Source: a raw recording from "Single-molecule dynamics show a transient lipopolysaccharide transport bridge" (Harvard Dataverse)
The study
The authors film single dye-labelled subunits (LptA to LptE) of the machine that carries LPS from the inner to the outer membrane, in bacteria inferred to be live Escherichia coli. The collection holds many movies across subunits, induced proteins and LpxC inhibition, with controls.

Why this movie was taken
It is an uninduced control. The cells carry arabinose-inducible extra wild-type LptC, but no arabinose was given; the partner movies are induced. Yellow to white is labelled LptC, the inner-membrane-anchored subunit (tag and dye unknown). Blue is one inverted phase-contrast still from about 23 s earlier, repeated in every frame: it cannot show change and may be offset. TIRF lights only the cell side next to the coverslip. The 150 frames, 0.10 s apart (0 to 15.2 s), start a 51 s recording; no stimulus is recorded. The crop is 30.7 µm wide (0.080 µm per pixel), lightly smoothed, background-subtracted, with fixed contrast and no bleach or drift correction. Spots can vanish by bleaching, blinking or leaving the lit zone; some may be dye on the glass.

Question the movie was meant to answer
How do single labelled LptC molecules behave without induced extra LptC, for comparison with induced cells?

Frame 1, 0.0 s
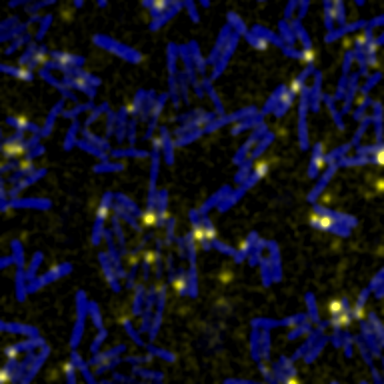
LptC is the inner-membrane link in the machine that carries LPS to the surface of *E. coli*. In other work, the ATPase LptB₂ powers LptF and LptG to pull LPS out of the inner membrane. LptC is anchored beside them by a single transmembrane helix and passes the LPS to LptA in the periplasm, which bridges to LptD/E in the outer membrane. An LptC molecule held in a complete bridge is tied to both membranes and should barely move, whereas free LptC or an unbridged LptB₂FGC complex should diffuse along the inner membrane. Motion is therefore a readout of assembly, and these uninduced cells give the baseline before extra wild-type LptC can compete for partners.

At this moment only a sparse subset of LptC is visible, as separate diffraction-limited spots on rod-shaped cells, often along an edge or near a pole, while many cells show none. The brightest spots may hold more than one dye. A faint haze over some cells could be fast LptC blurred within the exposure, out-of-focus molecules or autofluorescence. Several spots lie on apparently bare glass, so they are probably adsorbed dye, or sit on cells displaced since the earlier still. One frame cannot separate bridged from mobile LptC; that needs tracking over time.

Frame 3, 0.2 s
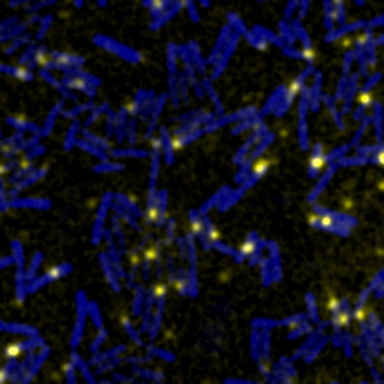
LptC already splits into movers and near-stationary molecules, as expected if only part of the pool is held in bridges. Near the middle of the field, two LptC spots less than 1 µm apart separate to about 1.6 µm in 0.2 s. One shifts roughly 0.6 µm, more in the first 0.1 s than in the second, and the other about 0.3 µm. If these are the same two molecules throughout, they are not in one complex. A nearby spot moves about 0.5 µm and dims. Steps this size suit an inner-membrane protein diffusing without an outer-membrane anchor, either alone or in an unbridged LptB₂FGC complex.

By contrast, the bright LptC near one rod's end stays within about 0.1 µm, which also argues against stage drift. It could be bridged, but two steps are too few to exclude slow diffusion or stuck dye. Other spots appear or vanish within one frame, probably by blinking, bleaching or crossing the lit zone, so these are not evidence of bridges forming or breaking.

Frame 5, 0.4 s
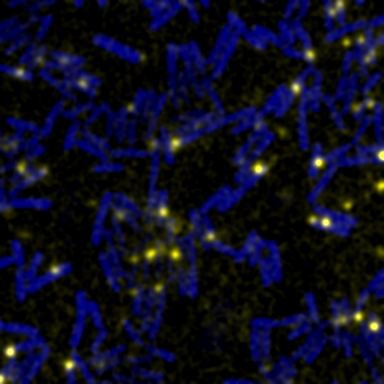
The two LptC behaviours persist, and a held population is becoming easier to recognise. Two LptC molecules about 1 µm apart on one rod each stay within about 0.1 µm, as expected if both are in bridges, though dye stuck to the glass would look the same. Meanwhile, a bright LptC on a cell in the cluster to their left shifts about 0.4 µm by 0.3 s, dims and is gone at 0.4 s. This fits an unanchored molecule diffusing round the cell's curved side out of the lit zone, but mid-exposure bleaching would also explain the dimming.

One LptC appears abruptly among the central cells at 0.3 s and remains in place at 0.4 s. It may have become bridged after diffusing in, but a dye recovering from a blink is at least as likely. With such brief visible lifetimes, the baseline must come from pooled tracks; these few frames show no trend toward more or fewer bridges.

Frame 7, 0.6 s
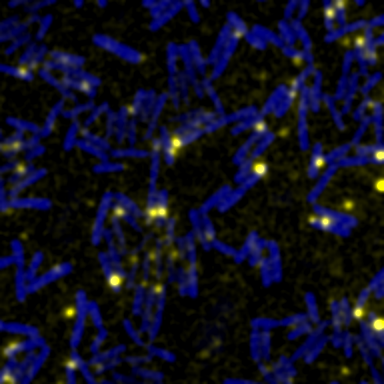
Both LptC behaviours continue, and the newcomers now show how poorly immobility alone identifies a bridge. At one rod's lower pole, LptC signal appears at 0.5 s as an elongated or double spot, then at 0.6 s becomes one compact, very bright spot. A single LptC may have diffused in, blurred within one exposure and then slowed, perhaps by joining a bridge. Two molecules passing within the resolution limit would look the same, so capture is only a guess.

The two bright central LptC spots, about 2 µm apart, dim by 0.6 s almost without shifting. This suggests dye blinking or partial bleaching, not LptC released from a bridge, which should wander off. On the right-hand rod, the pair noted earlier still holds position, strengthening the case for confinement. Yet a spot that appears on bare glass at 0.5 s is just as still, so adsorbed dye can mimic bridged LptC; location on a cell and longer tracks must separate them.

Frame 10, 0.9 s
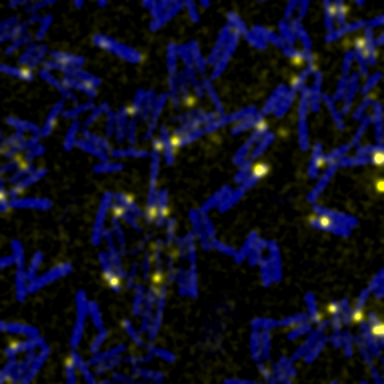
Two LptC molecules, rather than one captured molecule, now best explain the bright signal at the rod's lower pole. It dims by 0.7 s, then resolves at 0.8 s into two spots about 0.6 µm apart; the one farther from the pole fades by 0.9 s while the polar one stays. This weakens the capture guess, and the two were probably passing within the resolution limit, not sharing a complex.

Dye photophysics also shapes this baseline. In the close central pair, the left LptC dims, then brightens at 0.9 s in nearly the same place, as a blinking dye on confined LptC would, while its neighbour shifts about 0.2 µm. A bright spot on bare glass fades in place and is gone by 0.8 s, so disappearance need not mean LptC moved.

On the right-hand rod, the brighter LptC stays put and its partner dims in place. That remains compatible with bridging, with no sign of a changing bridged fraction.

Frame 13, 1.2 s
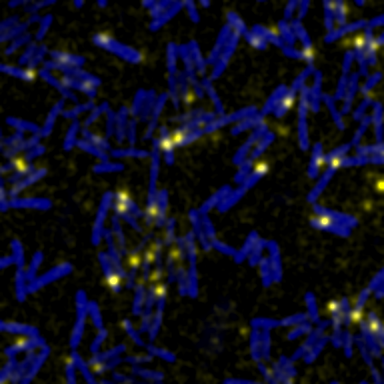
LptC's held and mobile populations now appear side by side. Among the upper-right cells, one LptC stays within about 0.1 µm while another next to it takes successive steps of about 0.3 to 0.6 µm. This fits one molecule tethered and the other diffusing in the inner membrane, though crowded cells leave some doubt about its identity. The brighter LptC on the right-hand rod has now held position since at least 0.4 s, strengthening the case for confinement, but a bright spot on bare glass is equally still.

Among the lower central cells, one LptC seems to jump about 1 µm, but both positions are lit at 1.0 s before the first fades. Two molecules, one appearing and one blinking or bleaching, explain this better than a single mover. Another LptC appears at a junction between rods at 1.0 s and stays there to 1.2 s; dye recovery or arrival followed by tethering could explain it. The bridged fraction shows no clear change.

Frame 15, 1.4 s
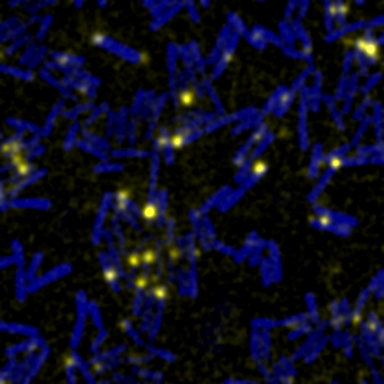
LptC again splits into tethered and mobile molecules, with no clear shift between them. The bright LptC near a rod's end and another at a junction between right-hand rods each stay within about 0.15 µm, as expected of molecules held in a bridge. The right-hand rod's LptC also keeps its place while dimming.

The signal at the lower end of a rod in the lower central cluster dims at 1.3 s, then reappears compact at 1.4 s about 0.5 µm along the cell. That could pass for one diffusing LptC, but a second, dimmer LptC was already lit within about 0.25 µm of the new place. The polar dye going dark beside it is the simpler reading. At the central rod's lower pole, LptC signal brightens abruptly at 1.3 s, probably because a dye recovers or a second LptC comes within the resolution limit. Among the upper-right cells, two LptC molecules 1.2 µm apart close until their spots overlap by 1.4 s, so motion is clearest there. They are probably only passing, and may be on different cells.

Dye loss complicates the comparison: a bright spot on bare glass nearly vanishes within 0.1 s, and the junction LptC's neighbour fades in place. Both fit bleaching or blinking better than release from a bridge.

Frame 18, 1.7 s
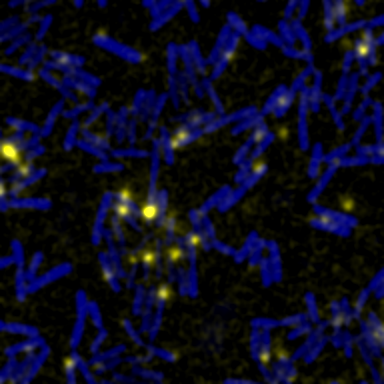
LptC that looked bridged is now mostly going dark where it sits, which says more about the dye than about bridge lifetime. The right-hand junction LptC nearly vanishes between 1.4 and 1.5 s, and the rod-end molecule and the right-hand rod's LptC dim without leaving their places. Bleaching or blinking explains this better than release, so tethers may outlast these tracks. The very bright signal at the central rod's lower pole persists within about 0.1 µm, but its brightness may mean several dyes.

Mobile LptC remains too. Among the upper-right cells, the merged signal is compact at 1.5 s, then splits by about 0.9 µm at 1.6 s before one spot disappears. This supports the passing explanation over a shared complex. Another LptC, beside the right edge of the lower central cluster, shifts nearly 1 µm over 0.3 s while brightening, as unanchored diffusion would allow, though successive blinks of neighbours could mimic it. At the far-left cluster, two signals draw together into one, probably another chance overlap.

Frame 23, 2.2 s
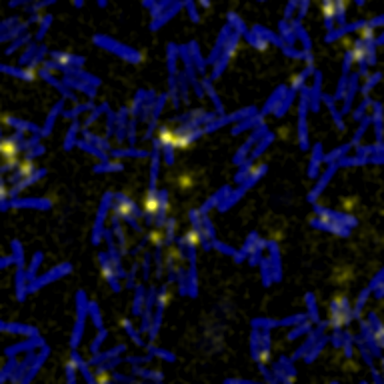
LptC now shows that tethered and free are not the only options on this time scale. The very bright signal at the central rod's lower pole, previously still, creeps about 0.5 µm up the rod over 0.5 s while other LptC spots hardly shift, so stage drift is unlikely. This weakens the idea that it is firmly bridged. A slowly diffusing complex could do it, as could several unresolved dyes whose balance changes as some go dark, since it dims at 2.1 s and recovers at 2.2 s.

LptC at the right edge of the lower central cluster stays within about 0.2 µm, still consistent with bridging. A neighbour holds until 2.0 s, then gives way to a faint smear about 0.8 µm away, which may be release, or bleaching beside a second molecule already lit there. In the lower-right cluster, an LptC appears at 1.8 to 1.9 s and shifts about 0.6 µm over the next 0.3 s, then spreads and dims at 2.2 s. This fits an unanchored molecule moving out of the lit zone, though dye loss could end it too.

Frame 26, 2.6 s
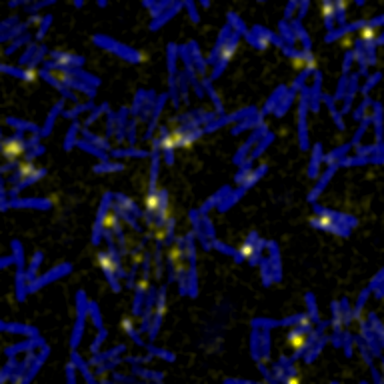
LptC keeps its mixed behaviour, and the best evidence for tethering is a molecule that brightens again where it had dimmed. On the right-hand rod, LptC stays within about 0.2 µm while its signal strengthens by 2.6 s, as expected if the dye fluctuates while the protein remains held. LptC at the right edge of the lower central cluster instead dims in place and is gone by 2.4 s; a spot on bare glass also vanishes in place, so bleaching needs no unbinding.

The bright signal at the central rod's lower pole hardly moves until 2.4 s, then shifts about 0.4 µm up the rod. Such halting motion fits slow diffusion or several unresolved dyes better than a firm bridge. On the small cell group right of centre, LptC appears broad at 2.4 s and sharpens nearly in place. It may have slowed on joining a complex, but dye switching is equally plausible. A 1.6 µm "jump" in the lower central cluster is probably two molecules, being too fast for membrane diffusion.

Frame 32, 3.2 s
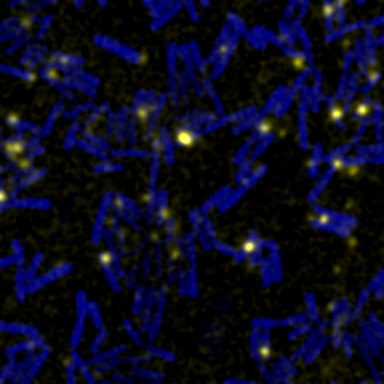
LptC gives its clearest sign of restricted motion so far. On the small cell group right of centre, LptC takes one step of about 0.3 µm at 2.9 s, then stays within about 0.1 µm to 3.2 s while remaining bright. LptC on the right-hand rod also holds position. Both fit bridging, although a slowly moving complex is not excluded.

At the central rod's lower pole, LptC nearly disappears at 2.8 s and reappears in the same place at 2.9 s. This favours blinking on a confined molecule over exit and return; immobile spots elsewhere stay as bright as before, so neither focus nor illumination changed. It then shifts about 0.4 µm at 3.1 s and dims, so its hold is not rigid.

Among the upper-right cells, an apparent 2 µm jump is two molecules, both lit at 2.8 s. In the lower-right cluster, one LptC fades as another brightens on a different rod, each in place, so neither shows a bridge breaking or forming.

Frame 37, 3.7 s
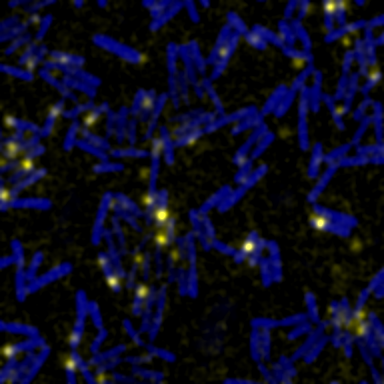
LptC shows both sustained holding and motion that ends in a pause. On the small cell group right of centre, the bright LptC has now stayed within about 0.1 µm since 2.9 s, so it remains the best candidate for a bridged molecule. In the lower central cluster, another LptC takes two steps of about 0.3 µm from 3.4 to 3.6 s, then stops at 3.7 s. This may be capture by a partner, but one still step is too little to tell.

The right-hand rod's LptC, which I had read as held, shifts about 0.4 µm by 3.4 s while brightening, then stays. Its tether is either loose, or a second, unresolved molecule lit up.

Two apparent changes look like separate molecules. A very bright signal on the chain of rods above the lower central cluster splits by about 0.6 µm at 3.3 s before both parts fade, and a 2 µm "move" along a lower-left rod leaves signal at both positions. The neighbouring upper-right pair goes dark in place by 3.6 s, as bleaching or blinking would cause.

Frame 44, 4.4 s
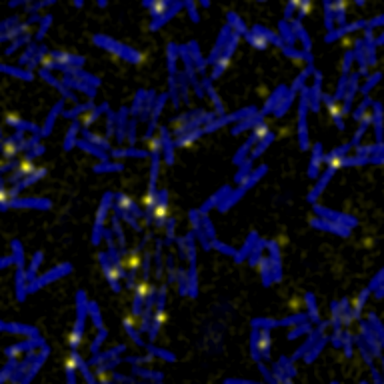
LptC's tracks are ending mostly through loss of signal, so these disappearances set a lower limit on holding time, not a bridge lifetime. On the small cell group right of centre, the best candidate for bridged LptC holds until 4.1 s, shifts about 0.3 µm at 4.2 s and is gone at 4.3 s. Release followed by escape from the lit zone is possible, but so is slight slack in the tether followed by bleaching. The right-hand rod's LptC also shifts, by about 0.4 µm toward the rod's end, as it dims and is gone at 4.1 s. It may have come loose, or a dim neighbour there may have outlasted a bleaching dye.

In the lower central cluster, one LptC stays within about 0.2 µm from 3.8 s, consistent with tethering. Its neighbour blurs and dims at 4.2 s, then recovers nearly in place by 4.4 s, favouring blinking on a confined molecule over exit and return. At the right-hand junction, an apparent 1.4 µm jump shows both positions lit at 4.2 s, so it is probably two molecules.

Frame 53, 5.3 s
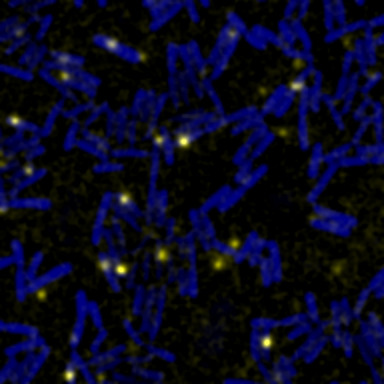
LptC shows held and slowly moving molecules side by side near the central rod's lower pole. One LptC stays within about 0.1 µm until 4.7 s, then is gone at 4.9 s. Its neighbour creeps about 0.8 µm toward the cell's upper end by 4.9 s, then dims. The contrast rules out common drift; the mover is too slow for the freest LptC seen here, so it may be in an unbridged complex or only intermittently tethered.

Just to their left, another LptC holds within about 0.2 µm through 5.1 s, making it a good candidate for a bridge, though it shifts about 0.3 µm at the end. On a lower-left rod, LptC travels about 1 µm by 5.0 s, then pauses to 5.3 s, which suggests capture but could be chance.

In the lower-right cluster, LptC dims from 4.9 to 5.1 s and rebrightens within about 0.5 µm, favouring dye fluctuation on a loosely confined molecule. A steady spot beside the cells right of centre may be adsorbed dye.

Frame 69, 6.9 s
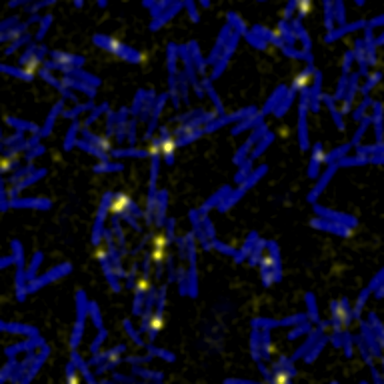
LptC on the isolated rod at upper left shows that confinement comes in degrees. It stays within about 0.3 µm of its average place while its brightness fluctuates, with no crowded neighbours to confuse its identity. Yet it wanders over that area far more than equally bright spots on bare glass, so it is neither stuck dye nor rigidly held. A loose bridge could do this, but in other work the inner-membrane protein TonB roams a zone of similar size (about 0.27 µm radius) even without ligand [PMC5147803], so it need not be in a bridge. At the top of the lower central cluster, two LptC molecules remain 0.5 to 0.9 µm apart from 5.6 s and brighten, as separately confined molecules would.

In the middle of that cluster, LptC appears to hop about 1.5 µm up and back, but by 6.9 s both sites are lit, favouring two intermittently visible molecules over one shuttling. Another, near the cluster's left edge, dims at 5.6 s and rebrightens in place before vanishing, again suggesting blinking.

Farther down, LptC nearly goes dark at 5.9 to 6.0 s, returns to the same place until 6.4 s, then shifts about 0.5 µm along its cell, suggesting slow or loosely tethered motion. No change in bridged fraction is evident.

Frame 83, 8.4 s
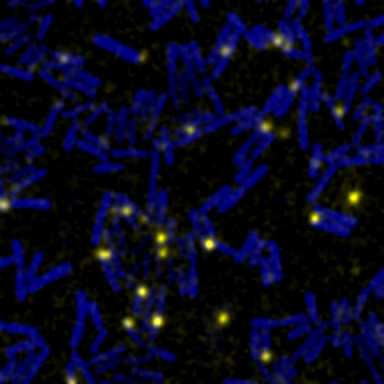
LptC shows a possible change from held to mobile at the top of the lower central cluster. One of the pair there is gone by 7.1 s; the other stays within about 0.1 µm until 7.9 s, then shifts roughly 0.7 µm by 8.4 s. It passes through intermediate places, smears at 8.2 s and is compact again at 8.3 s, as one molecule set moving would. That could be release from a bridge, but a fainter LptC stays lit near the starting place, so one dye dimming beside another is not excluded.

In mid-cluster, two LptC molecules separate from about 1.0 to 1.9 µm by 7.9 s, then draw back to 1.2 µm. Their slow to-and-fro motion fits unbridged complexes or loose tethers, and confirms two molecules. Farther down, LptC that shifted earlier now stays within about 0.3 µm, a better candidate for bridging.

The isolated upper-left rod's LptC shifts about 0.5 µm as it fades and is gone by 7.8 s. Bleaching or movement out of the lit zone could end that track, so it reveals no bridge lifetime. Spots on bare glass are steadier than this, and no trend in the bridged fraction is evident.

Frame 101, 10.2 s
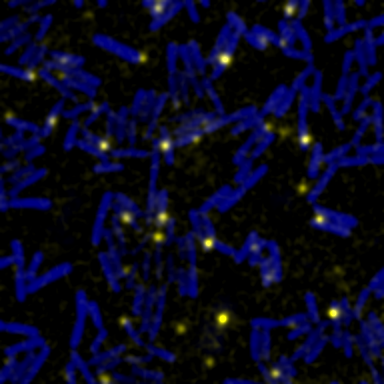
LptC's held and slow-moving forms are again both visible. At the cell end where the chain of rods meets the right edge of the lower central cluster, LptC stays within about 0.1 µm for all 1.8 s, a strong bridge candidate. At another cell end, in the upper chain of rods, a different LptC lights up only at 9.1 s and then holds to 10.2 s. On the uppermost central rod, LptC first shifts about 0.7 µm, dims at 9.0 s, returns by 9.3 s and stays nearly put, favouring blinking on a confined molecule. LptC at the upper-right rod junction instead creeps about 0.7 µm by 9.6 s, then fades. That suits a slowly diffusing complex or loose tether.

The mid-cluster pair fades by about 9.8 s, and signal is back near the upper site at 10.2 s, again suggesting blinking. Three LptC farther down are gone by 9.0 s, so their tracks give no bridge lifetime.

Not every signal on bare glass is still: beside the right-hand rod, one spot is followed by a brighter one about 1.6 µm away, which then vanishes, perhaps loose dye or debris. No trend toward more or less bridging is evident.

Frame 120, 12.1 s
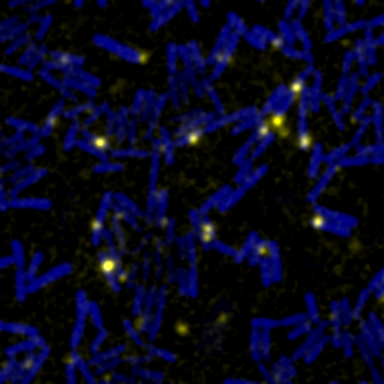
LptC shows the clearest change so far from hold to motion. At the right edge of the lower central cluster, the LptC that had held within about 0.1 µm stays put to 10.5 s, dims, then moves about 0.6 µm in steps by 11.1 s. It sets off while its nearest visible neighbour is still more than 1.5 µm away, so this is probably one molecule changing state, as release from a bridge or a loosened tether would allow. The two spots, 1.6 µm apart at first, then overlap near 11.2 s, separate and close again to about 0.7 µm; after the overlap their identities are lost.

At the cell end in the upper chain of rods, a different LptC stays within about 0.2 µm until about 12.0 s despite dimming at 10.8 and 11.3 s, a hold of nearly 3 s since it lit at 9.1 s. It is nearly dark at 12.1 s; the LptC brightening on the adjoining rod was already lit, so it did not hop. At the upper-right rod's lower end, LptC goes dark at 11.8 s and returns within about 0.4 µm, favouring blinking on a confined molecule.

A bright spot on bare glass holds until 11.8 s, then nearly vanishes, so duration alone cannot prove bridging.

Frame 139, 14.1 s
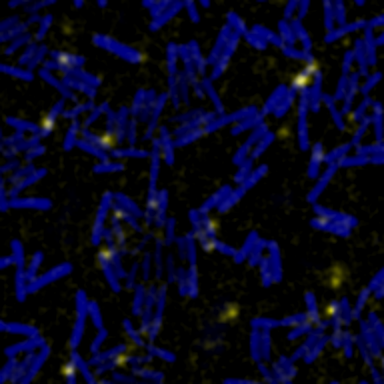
LptC shows a hold that gives way to slow motion. At the left side of the lower central cluster, a bright LptC stays within about 0.1 µm until about 13.4 s, then creeps about 0.8 µm along the cells by 14.1 s while dimming. It passes through each intermediate place, so one molecule moving, as release into a slowly diffusing complex would allow, is likelier than a fade beside a second molecule.

Two strong bridge candidates end differently. LptC at the upper-right rod's lower end and LptC on the isolated right-hand pair each stay within about 0.2 µm to 13.1 s and are dark by 13.5 s; faint signal then returns near the second site. Dye loss explains this better than unbinding.

The pair at the right edge of the lower central cluster drifts apart from about 0.7 to 1.7 µm by 13.0 s. From then on signal stays near these two places, one or the other brighter in turn, as two loosely confined LptC molecules with blinking dyes would. On the uppermost central rod, two signals about 1 µm apart at 12.8 s weaken my reading of one blinking molecule there. No change in bridged fraction is evident.

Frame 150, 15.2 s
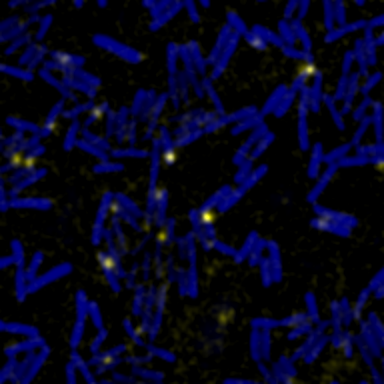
LptC gives a clear example of a held molecule whose dye switches. In mid-cluster, one lights up by 14.3 s, stays within about 0.1 µm until 14.8 s, is dark at 15.0 s and returns dimmer in almost the same place at 15.2 s. A bridged LptC with a blinking dye would do this.

At the cluster's right edge, brightness seems to jump about 1.8 µm between 14.5 and 14.7 s, but both sites are lit each time, so these are two molecules. The upper one then holds within about 0.25 µm, which again suggests a loose tether. At the upper-right junction, one LptC holds while its neighbour creeps about 0.6 µm toward it.

Over these 15 s, uninduced LptC therefore shows held, slow and faster behaviour without a visible trend. Their proportions, and any effect of extra LptC, need pooled tracks and the induced movies.

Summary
LptC is anchored in the inner membrane, where LptB₂FG extracts LPS, and passes that LPS to the periplasmic LptA bridge. A complete bridge ties LptC to both membranes, so motion is an indirect readout of assembly. Throughout these 15 s, labelled LptC showed a mixture of behaviours.

- Faster molecules: some took steps of about 0.3 to 0.6 µm per 0.1 s (0.2 s, 1.0–1.2 s), as expected of unbridged LptC.
- Held molecules: others stayed within about 0.1 to 0.2 µm for a second or more. Examples are the small cell group right of centre (2.9–4.1 s), the right edge of the lower central cluster (8.3–10.5 s) and, separately, a cell end in the upper chain of rods (9.1–12.0 s).
- Slow, halting or loosely confined molecules: a third set crept along cells (1.7–2.6 s, 4.4–4.9 s, 13.4–14.1 s) or wandered within about 0.3 µm, as on the isolated upper-left rod (5.3–6.9 s).

Across trackable spots over cells, the typical displacement in 0.4 s was about 0.3 µm, against about 0.06 µm on bare glass. Only about 15% of tracks over cells moved less than 0.12 µm, and this shows no trend through the movie. Most losses occurred in place and some signals returned there, pointing to bleaching and blinking. Bright spots fall from about 33 to 11 per frame, probably because dyes bleached.

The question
This movie answers the question partly. Without induced extra LptC, single labelled molecules are heterogeneous: most move, a minority are held for seconds, and others move slowly or in pauses. The clearest holding is at 8.3–12.0 s, at two separate cell ends; mobile LptC beside held LptC is at 1.0–1.2 s. Fixed spots and contrasting neighbours at 4.4–5.3 s rule out drift as the cause.

Confinement is consistent with bridging but does not prove it. Spots on bare glass can be equally still, and in other work the inner-membrane protein TonB is confined to about 0.27 µm radius without ligand [PMC5147803]. Conversely, inner-membrane proteins linked across the envelope take on the restricted motion of outer-membrane proteins [PMC5852019]. Crowding, overlaps and blinking also blur identity.

I cannot give the bridged fraction or bridge lifetime, and one control cannot show what extra LptC does. In a rough comparison, two more uninduced movies had 17 to 18% of cell tracks below 0.12 µm, and two induced ones 4 to 6%. That would fit competition for partners, but the gap shrinks when only brighter spots count. Pooled tracks are needed.

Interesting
1. Slow, halting LptC (1.7–2.6 s, 8.4–9.6 s). This could be unbridged LptB₂FGC, a partly assembled or loosely tethered bridge, or unresolved dyes. I am moderately sure of the motion but not its cause. Compare diffusion of LptC and LptB₂FG, including mutants that block LptC–LptA contact.

2. Possible changes of state. LptC holds and then moves at 10.5–11.1 s and 13.4–14.1 s, in each case through intermediate places, and less clearly at 7.9–8.4 s, where a second dye is lit. It moves and then pauses at 3.4–3.7 s and 5.0–5.3 s. These could be bridge release and capture. The hold-then-move motion is fairly clear, its cause is not. Use sparser, more photostable labelling and two-colour tracking with LptA or LptD.

3. Recurrent signal in the same regions. The top of the lower central cluster has a spot within 1 µm in about 90% of frames, and the upper-right junction in about 70%. The central rod's lower pole is lit almost continuously to 4.5 s but rarely afterwards. One dim spot on the upper-left cells is lit for all 15 s without moving, unlike the other LptC, so it may be stuck dye or autofluorescence. Recurrence is fairly clear, LptC enrichment doubtful. Map localisations against simultaneous outlines and a uniform membrane marker, with unlabelled-cell controls.

